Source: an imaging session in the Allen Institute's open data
# A surge to new pictures fades within minutes in the inhibitory cells of visual cortex

When this mouse was shown a new set of pictures, most inhibitory neurons in its primary visual cortex responded modestly. About one in sixteen responded enormously. These cells climbed for several seconds, stayed high between flashes, and did so for each of the eight pictures in turn. Within about five encounters with a picture, the excess was gone.

Two other things changed over the same minutes. A handful of interneurons that had been almost silent for the new pictures began to respond to them. And a large superficial population began to ramp up whenever a flash was left out, a behaviour usually associated with pictures known for days. All three changes were largely complete within the first ten minutes.

## The circuit and the experiment

Cortical inhibition comes from several families of cells. Parvalbumin cells inhibit the bodies of excitatory neurons, and somatostatin cells inhibit their dendrites. VIP cells mainly inhibit other interneurons, especially somatostatin cells, which inhibit them in return. Neurogliaform cells, common near the surface, supply slow and diffuse inhibition. In this four-month-old female mouse all the families carried the calcium indicator jGCaMP8s, so they were seen together but could not be told apart. Every cell-type name attached to a group below is a guess.

The recording followed 492 interneurons at eight depths, from 40 to 310 µm, in a column 400 µm wide. Activity is given as ΔF/F, the fractional rise of fluorescence above a cell's baseline.

A natural picture flashed for a quarter of a second every three quarters of a second. After a run of repeats, here called an appearance, it changed to another, and a prompt lick earned water. About 4% of flashes were omitted. Five minutes of grey screen preceded the hour-long task, and more grey and a short looping film followed it. In this protocol, this session introduces pictures that the mouse was not trained on.

The mouse ran for 88% of the task. It reported 71 of 109 changes in the first 25 minutes, then all but stopped, reporting 6 of 199. The basic visual responses were as expected. Flashes excited 93% of the cells, and the population reached half its peak in about 0.1 s, both early and late in the hour. Changes evoked more activity than repeats in 69%. Thirty cells drawn at random were enough to identify the picture on 85% of test flashes.

## A few cells report that a picture is new

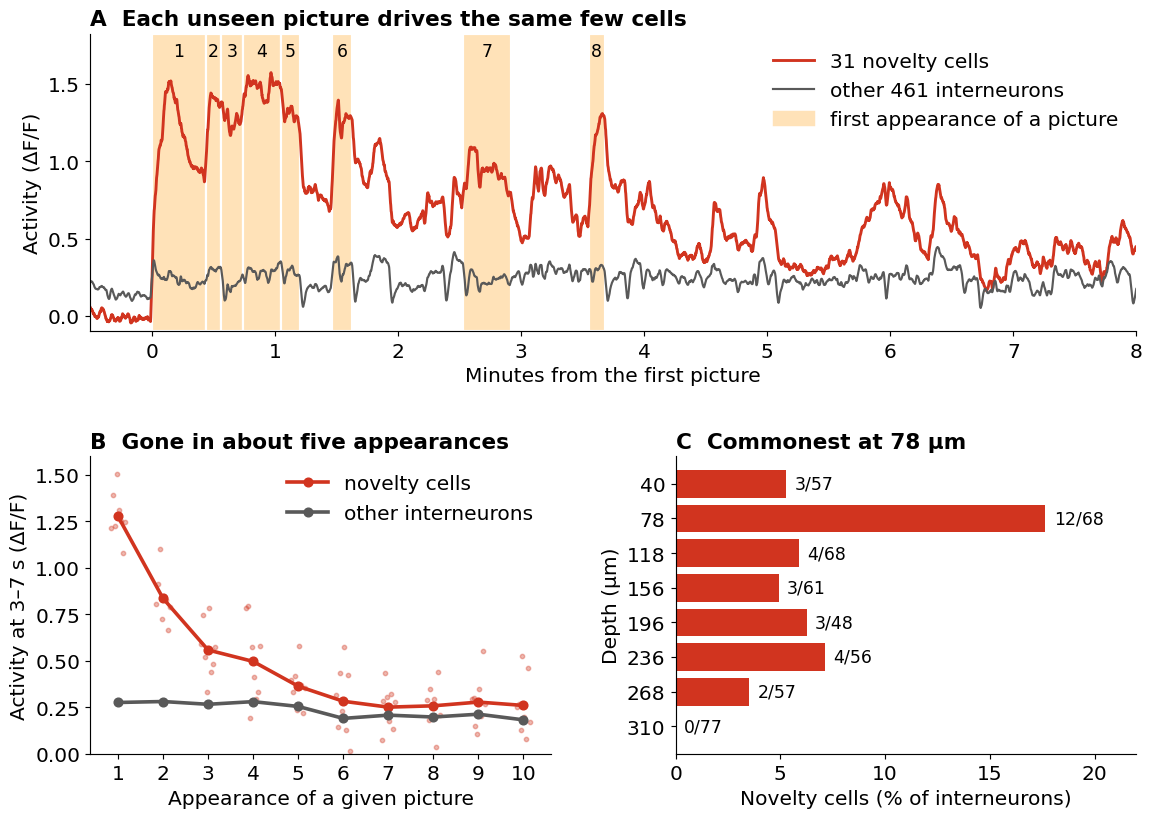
Thirty-one cells, 6% of the population, stood out in the first minute. Their activity exceeded both its earlier and its later level by more than three times its usual fluctuation. No cell did this in any minute after the fifth. These novelty cells rose from 0.05 on the grey screen to 1.31, while the other interneurons rose from 0.15 to 0.25. They supplied 46% of the population's summed increase. They are the extreme end of a continuum, and a looser criterion admits 56 cells.

Their response was slow. With the first picture it accumulated over a dozen flashes and peaked after about nine seconds. It also belonged to each picture separately. The eighth picture did not arrive until three and a half minutes in, when the cells had sunk to 0.59, and it drove them straight back to 1.25. Within the first five minutes, unseen pictures evoked 0.44 more than returning ones, allowing for elapsed time and running speed. Cells chosen on the first picture alone behaved the same way for the other seven.

Every picture evoked less on its second appearance than on its first. The average fell from 1.28 to 0.84, then 0.56, and reached 0.28 by the sixth appearance. The excess halved about every 30 flashes of a picture, which is under eight seconds of actual viewing, although a general decline over the opening minutes contributed too.

The mouse slowed down when the task began, but later pictures seen at the same speed evoked only 0.23. The first minute of the film, which also followed five minutes of grey, evoked 0.21. Novelty was not the only thing that drove these cells, however. As the film looped they grew more active, averaging 0.46 over its last three minutes with brief peaks above 1. The opening surge came from the cell bodies, which brightened by 55% while the tissue around them brightened by 6%.

Novelty cells were commonest at 78 µm, near the lower border of layer 1, where they made up 12 of 68 cells. None of the 77 cells at 310 µm qualified. The three at 40 µm were peculiar. Unlike most interneurons they were more active when the mouse slowed, and through the rest of the hour they broke long quiet stretches with occasional large bursts.

VIP cells are known to be driven by novel pictures in this task (Garrett and colleagues, 2020), so a subset of them is the natural candidate. Neurogliaform cells would also fit the depth. A plausible mechanism is that these cells pool many excitatory inputs, and that the inputs recruited by each picture weaken with use. A burst of arousal at each unseen picture could contribute too, and the pupil was not available to test this. Either way, something in the brain had to remember which pictures had already been shown.

## A picture becomes slightly new again when it stays away

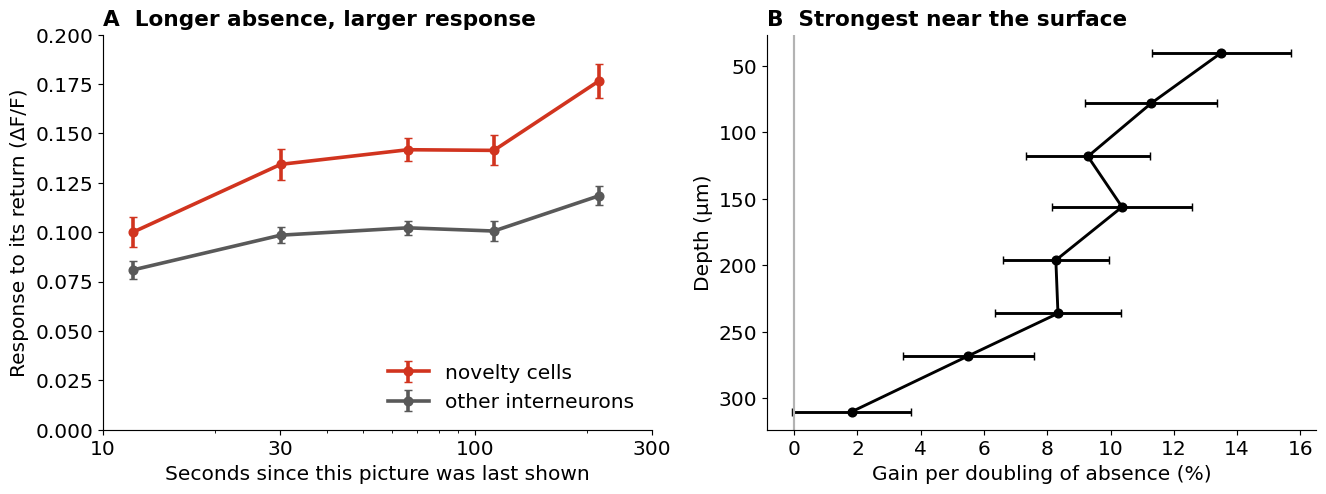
After the opening minutes, the interneurons still carried a record of when each picture had last been seen. Pictures returned after anything from eight seconds to more than six minutes, with other pictures in between. Across 294 changes, the population's response to the first flash was 0.08 after an absence of under 20 seconds and 0.12 after more than 150 seconds. In the novelty cells it grew from 0.10 to 0.18. These figures allow for the picture itself, its predecessor, running, reward and time in the session.

The effect was modest on single trials (correlation 0.30) but well beyond shuffled data. It was individually reliable in 88 cells, and ran the other way in two. It persisted, more weakly, late in the session when the mouse was not licking, and was absent from the flash just before the change. Recovery was uneven, with little difference among absences of 30 to 150 seconds.

This memory was graded by depth. Each doubling of the absence added about 14% to the response at 40 µm, 8% near 200 µm and 2% at 310 µm. The gradient was shallower, from 10% to 4%, when light from the surrounding tissue was left in, and that tissue showed a weaker gradient of its own. Cells that had surged most at the start tended to be the most sensitive to absence later (rank correlation 0.37).

The simplest reading is that one picture-specific adaptation underlies both effects, and that it partly wears off over minutes. Its strength near the surface suggests that it builds up within cortex or arrives through feedback to layer 1, because adaptation inherited from the main thalamic input should also be plain in the deepest cells. That is a guess, since the inputs were not recorded and some thalamic axons also reach layer 1.

## The ramp during a missing flash takes minutes to appear

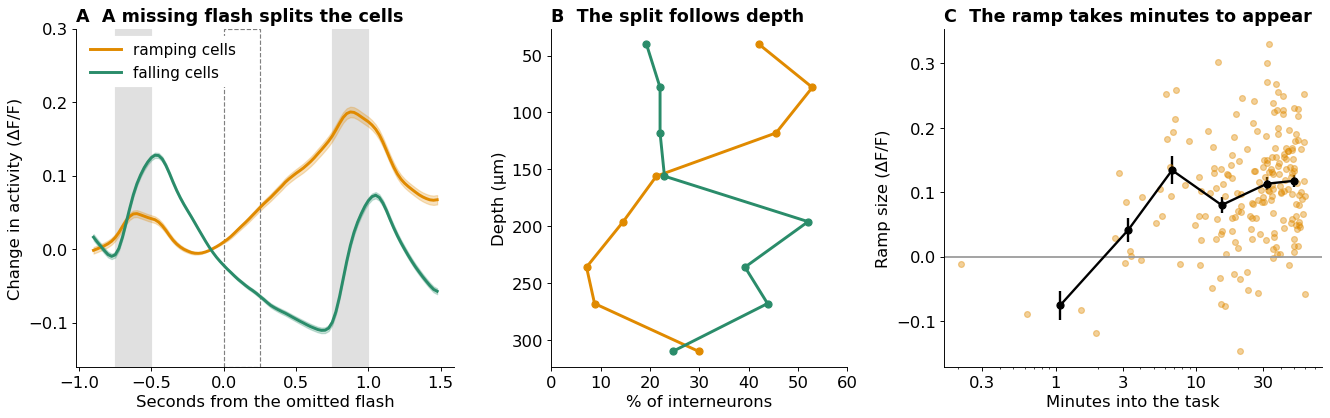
An omitted flash split the population. Activity climbed through the gap in 143 cells (29%) and fell in 146 (30%), the fall being partly the fading of the last flash's calcium signal. Ramping cells made up 47% of interneurons between 40 and 118 µm but only 10% between 196 and 268 µm, where falling cells were the larger group. Unexpectedly, ramping cells were common again at 310 µm, at 30%. They were largely distinct from the novelty cells, only three of which ramped.

The ramp does not look like surprise. It began about 0.15 s before the missing flash was due and continued smoothly through that moment. It was nearly the same size when running speed held steady. A cell's ramp was also well predicted by how much it preferred the long grey screen to the film, a comparison with no flash rhythm in it (rank correlation 0.76). Although most ramping cells gave a small response to each flash, they behave as if pictures leave them under a restraint that lifts during grey. Spike recordings in this task likewise show ramps that run uninterrupted through the omission (Nitzan and Buzsáki, 2025).

The unexpected part is when the ramp emerged. It averaged zero over the 12 omissions of the first five minutes, with a fall during the first four and a small rise during the next eight. It reached 0.13 over the next five minutes and 0.11 thereafter. The early sample is small and half of it had licks nearby. Still, the deficit remained after allowing for licking, speed and picture, and the six lick-free early omissions averaged only 0.04.

Garrett and colleagues found that VIP cells ramped during omissions of familiar pictures and did little during omissions of novel ones. If the ramping cells here include VIP cells, as their depth suggests, part of that transition may happen within minutes of first exposure. The alternative is that the ramp is weak at the start of any session, whatever the pictures.

## Six cells oppose the rest and wake as novelty fades

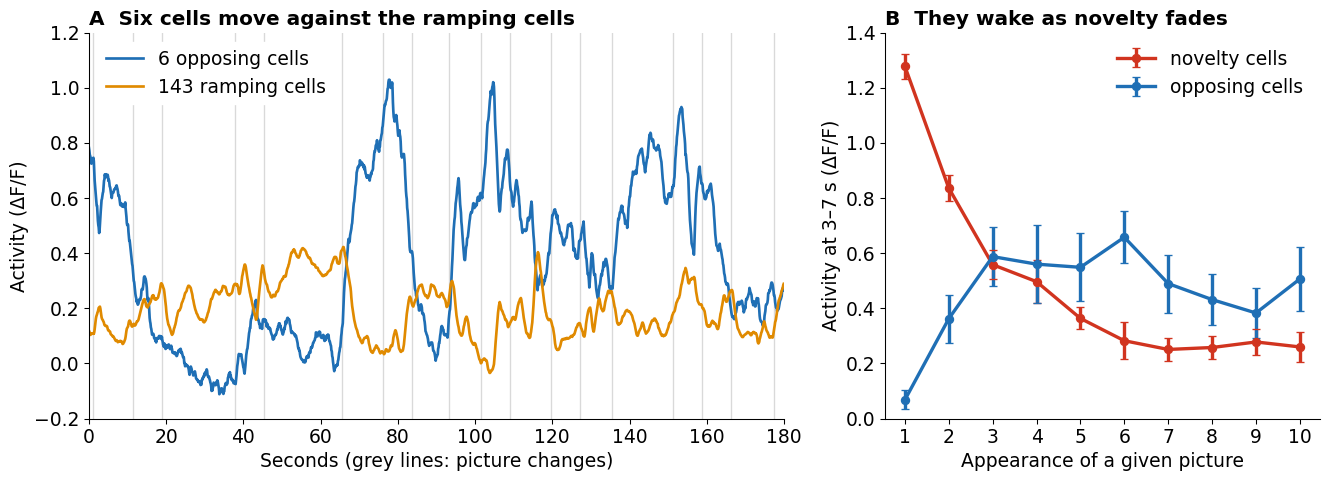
Interneurons mostly fluctuated together. Beyond what pictures, running and licking explained, a single shared fluctuation accounted for 16% of the remaining variance, against under 1% by chance, and 92% of cells followed it in the same direction. Correlations between pairs fell only gently with distance, from 0.15 for near neighbours to 0.10 beyond 300 µm. The novelty cells remained a team long after their surge. From the tenth minute on, their mutual correlation was 0.30, twice that of random cells from the same depths.

Six cells clearly went the other way, and about a dozen more leaned in that direction. A typical cell's fluorescence correlated at +0.47 with the fluctuations of the ramping population. For these six the figure lay between −0.24 and −0.52, and the opposition held in both halves of the recording. It was present in their uncorrected fluorescence, so it was not created by subtracting background light. Five lay at 156 to 196 µm and one at 78 µm. Although scattered across the field, they rose and fell together (mean correlation 0.39), in episodes lasting many seconds. All six fell during omissions. They were nearly silent on grey (0.06) and strongly driven by the film (0.89).

These cells were singled out by their behaviour after the tenth minute, so the opening minutes are an independent test. There they mirrored the novelty cells. They averaged only 0.07 on a picture's first appearance, 0.36 on its second and 0.59 on its third, and later settled near 0.42. The first appearance was below the later average for all eight pictures. Running speed did not account for the difference, though time since the start may explain some of it. Other falling cells were, on average, more active at first than later.

Their profile resembles that of somatostatin cells. Those cells prefer strong stimuli and are thought to compete with VIP cells (Millman and colleagues, 2020), and in layer 4 they become more active as a stimulus grows familiar over days (Hayden and colleagues, 2021). One guess is that novelty cells at first hold the opposing cells down. As novelty fades, the opposing cells would start to respond to pictures and to inhibit the ramping cells, which would then rebound whenever a flash is missing. The timing fits, but the last step fits poorly. Later in the hour the ramp was still 0.09 when the six had been silent, against 0.12 when they had been most active, so release from these cells is unlikely to be its main cause.

## The change signal is much the same with or without a lick

The interneurons registered a change about equally well whether or not the mouse reported it. On a scale where 0.5 is chance and 1 is perfect, their activity in the first 0.3 s distinguished a change from a repeat at 0.94 on hits. It scored 0.90 on misses while the mouse was working and 0.91 after it had quit. The early response, well before the typical lick at 0.48 s, did not reliably predict hit or miss. Activity just before the change was higher on hits, 0.24 against 0.19, but running speed and time in the session accounted for that.

The mouse was evidently still noticing changes after it quit. It braked by about 10 cm/s at changes it did not lick for, against about 2 cm/s at repeats. Its late misses probably reflect lost interest in the water.

Mistaken licks were of two kinds. Licks at ordinary repeats were preceded by no change-like pattern (0.52), and by a flash response that was slightly smaller than usual. While working, the mouse also licked at 24 of 48 flashes that followed an omission, against 7% of ordinary repeats, and those flashes did partly resemble a change. They scored 0.9 as a simple rise from the moment before, and about 0.7 after allowing for the slow decay of calcium. The falling cells responded about 30% more to them than to a repeat, against 70% more to a real change, probably because the longer gap let adaptation wear off. The flashes that drew a lick also tended to look more like a change than those that did not. The change signal may therefore sometimes mislead the mouse, but whether to act on it is probably settled elsewhere.

## Interneurons quieten while the mouse drinks

After a hit, mean activity fell by about half. In all, 376 cells (76%) dropped below their previous level and only 12 rose. The population fell on 72 of 77 hits and reached its low point about 1.5 s after the change. Of the 143 ramping cells, 135 were suppressed and none was excited.

The suppression is most secure in the ramping cells, which dimmed by 10% while the tissue around them dimmed by 6%. The other cells, on average, dimmed no more than their surroundings. That tissue contains interneuron branches and may really have quietened, but brain movement or eye closure during licking could also contribute.

The mouse stopped running to drink, and running is known to raise interneuron activity, but stopping explained only part of the fall. Rewarded stops lowered activity by 0.13. Stops from the same speed without licking, most of them later in the hour, lowered it by 0.04. Whether water itself is needed is less clear. Activity was at least as low during 15 long bouts of unrewarded licking, but 12 of them began with the mouse standing, and activity was on average low beforehand. The four sustained bouts that interrupted a run lowered it by 0.09, which hints that licking is enough.

The fall contrasts with the cortex-wide activation of VIP cells by reward reported during early learning of an auditory task (Szadai and colleagues, 2022). In a trained mouse that runs almost constantly, drinking may instead bring a brief pause in the arousal-related drive that keeps interneurons active.

## What this session suggests

These results come from one mouse, and a first encounter with each picture can happen only once. The newness of the pictures is taken from the protocol. There was no familiar set on the same day for comparison, so a milder effect of novelty lasting the whole hour would have gone unnoticed. Within those limits, the opening surge was strongest in a few cells, renewed by each unseen picture, and largely spent after a few tens of seconds of viewing. An average over the hour would all but hide it. Identifying the novelty cells and their six opponents molecularly would test whether this fast exchange runs through the VIP and somatostatin cells that express familiarity over days.

